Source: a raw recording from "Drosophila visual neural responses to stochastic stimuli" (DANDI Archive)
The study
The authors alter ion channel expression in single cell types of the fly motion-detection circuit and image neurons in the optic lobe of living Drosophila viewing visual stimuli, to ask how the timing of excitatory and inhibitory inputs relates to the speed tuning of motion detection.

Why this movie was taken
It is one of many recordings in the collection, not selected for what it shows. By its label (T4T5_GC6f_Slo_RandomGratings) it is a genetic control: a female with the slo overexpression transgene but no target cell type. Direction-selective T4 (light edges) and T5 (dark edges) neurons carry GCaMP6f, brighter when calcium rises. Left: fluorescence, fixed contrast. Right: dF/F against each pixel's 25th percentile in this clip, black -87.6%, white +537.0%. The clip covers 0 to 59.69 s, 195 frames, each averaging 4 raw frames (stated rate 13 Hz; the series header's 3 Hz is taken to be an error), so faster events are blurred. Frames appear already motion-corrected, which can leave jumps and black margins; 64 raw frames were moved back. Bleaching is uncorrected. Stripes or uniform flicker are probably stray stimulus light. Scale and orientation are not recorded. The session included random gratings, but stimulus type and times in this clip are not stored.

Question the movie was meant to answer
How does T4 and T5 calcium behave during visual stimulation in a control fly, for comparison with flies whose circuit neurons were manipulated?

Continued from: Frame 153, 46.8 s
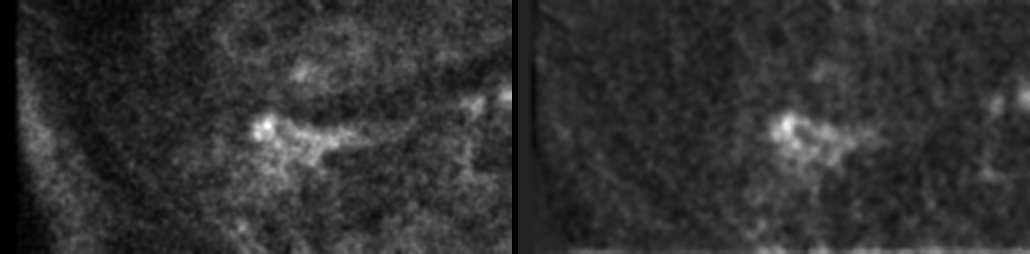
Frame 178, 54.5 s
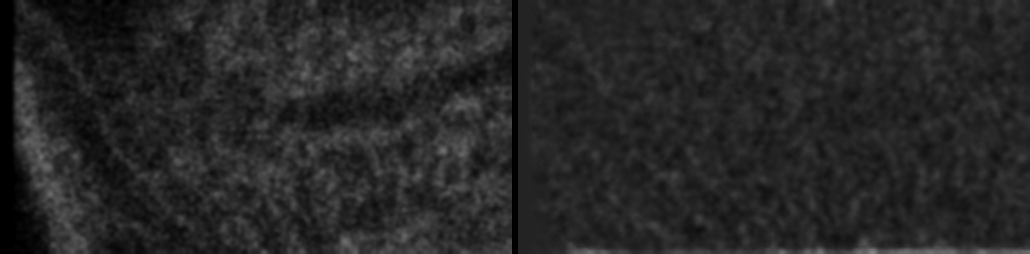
The fourth wave of calcium completes its run to the gap before T4/T5 terminals return to rest. At 47.1 s activity has passed the near end of the seam: the old cluster is fading and two fresh groups are lit closer to the gap. By 47.4 s the front is a diffuse patch there, spreading toward the upper margin, and by 47.7 s only its last spots remain. At 48.0 s the terminals are at baseline. From far end to gap the wave took about 2.5 s, like the others. The far-end row at the seam stays raised to 47.4 s and then falls silent.

A weak local episode follows. Short neurites at the lower edge stand out in turn, one from 48.3 s and another from 49.2 to 50.5 s. A faint patch at the seam's end nearest the gap is raised by about half from 49.5 to 50.5 s, and a small far spot joins it at 50.5 to 51.1 s. The tissue hardly shifts, so these are probably axons and a few weakly driven terminals, although a line sharpening in the gap leaves a slight depth change possible. From 51.7 to 54.5 s all are quiet, again pointing to intermittent or ineffective drive.

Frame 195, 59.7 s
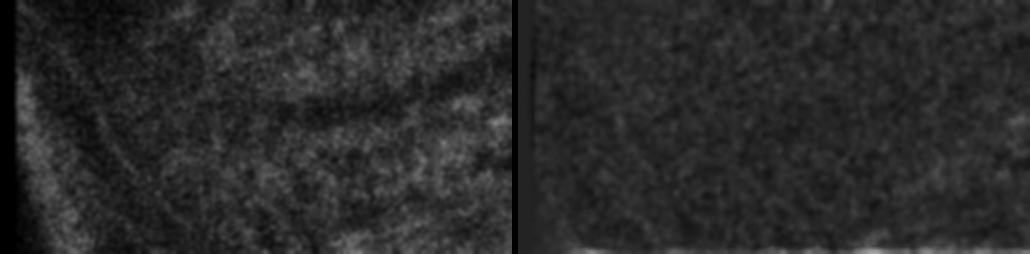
T4/T5 terminals end their rest with a weaker, scattered fifth burst of calcium, and are nearly quiet again as the clip ends. They are silent through 57.2 s. At 57.8 s a small cluster lights up beside the gap, peaks at 58.2 s at nearly twice its resting raw signal, and is gone by 58.8 s, when a faint patch shows partway along the band. A far cluster already rises at 58.2 s while the one beside the gap is at its peak, and activity then passes outward as an oblique row to the field's edge, where a spot is still raised at 59.7 s. The seam barely moves, so calcium entry is the cause.

Because near and far groups overlap with no front crossing between them at the earlier speeds, this is not another sweep. The far terminals are the ones active near 10 and 38 s. Other control flies are also active now without a clear sweep, and one repeats the pattern it showed near 9 s, so the burst is probably a stimulus-driven response to something other than an edge travelling along this path.

The lower part of the curved strip brightens by up to about 40% at 58.5 s with little tissue shift, perhaps weak dendritic calcium. Neurites along the gap change little and are weak evidence.

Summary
T4 and T5 neurons compare delayed and fast signals from neighbouring columns, so motion in one direction depolarises them and raises calcium, which GCaMP6f reports. In this movie most terminals rested near baseline, interrupted by brief, spatially ordered bursts. Two waves ran from the gap beside the curved strip to the far end of the neuropil (11.7–14.2 s and 23.7–26.5 s) along the same path, with activity fading behind each front within a few hundred milliseconds. Two ran the opposite way, nearer the dark seam, from the far end to the gap (33.2–35.4 s and 45.2–47.7 s). The curved strip, probably a dendritic layer, brightened about threefold with the first and third waves, its active zone moving in matching order, and hardly at all with the second and fourth. A weaker burst at 57.8–59.4 s was no sweep. A row at the seam (15.1–15.7, 21.5–24.6 and 46.5–47.4 s) and a far cluster (9.5–10.5, 37.2–38.5 and from 58.2 s) also fired outside the waves. Moving edges crossing the cells' receptive fields probably explain the waves. Brain movement, near 5.2, 19.7 and 32.0 s and around several bursts, altered or mimicked signals.

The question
Largely. In this control fly, T4/T5 calcium rises as brief, local events that travel through neighbouring terminals in either direction, crossing the view in about 2–2.5 s, with rest between. Frames at 12.0–13.8, 24.0–26.2, 33.2–35.1 and 45.2–47.7 s show this best; those at 0, 16.6, 40 and 54.5 s show the resting state. Five other flies of the dataset, three of them controls, show waves near the same clip times and with the same order of directions, so the waves are almost certainly locked to the stimulus, although its log is missing. Opposite waves using separate bands support direction selectivity, but the clip cannot give its strength, speed tuning or response delay. T4 and T5 share the sensor, and layers were not identified. Averaged frames and movement limit amplitudes and kinetics. The two flies with the calcium channel cacophony reduced in CT1 also show the waves, so their presence alone does not separate control from manipulated flies; amplitude and timing must be compared. One control clip cannot show what Slo does.

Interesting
1. Waves began near 11.7, 23.7, 33.2 and 45.2 s: about 12 s apart within a direction, about 9.5 s across the reversal. One regular sequence of edges would do this if each edge takes time to cross the eye and this patch is nearer one side. Shared timing across flies argues against an internal rhythm. High confidence for stimulus locking, low for the geometry. Test: align onsets with the stimulus log.

2. The strip answered the first and third waves but not the second and fourth, while terminals answered all four; two other control flies with a strip in view do the same. T4 and T5 dendrites lie in different neuropils (PMC6361130) and prefer light and dark edges (PMC5582866), so the strip may hold one type, and successive edges in each direction may alternate contrast. High for the difference, moderate for the cause. Test: show edges of one contrast, or label T4 or T5 alone.

3. Opposite waves took parallel bands, the first two deeper by about a fifth of the field's height, while the strip's zone moved down in the first and up in the third. One dendritic layer may serve opposite subtypes whose axons separate into two lobula plate layers. Moderate, because the plane shifted early in the third wave; the fourth, in stable tissue, used the same band. Test: label one subtype during opposed edges.

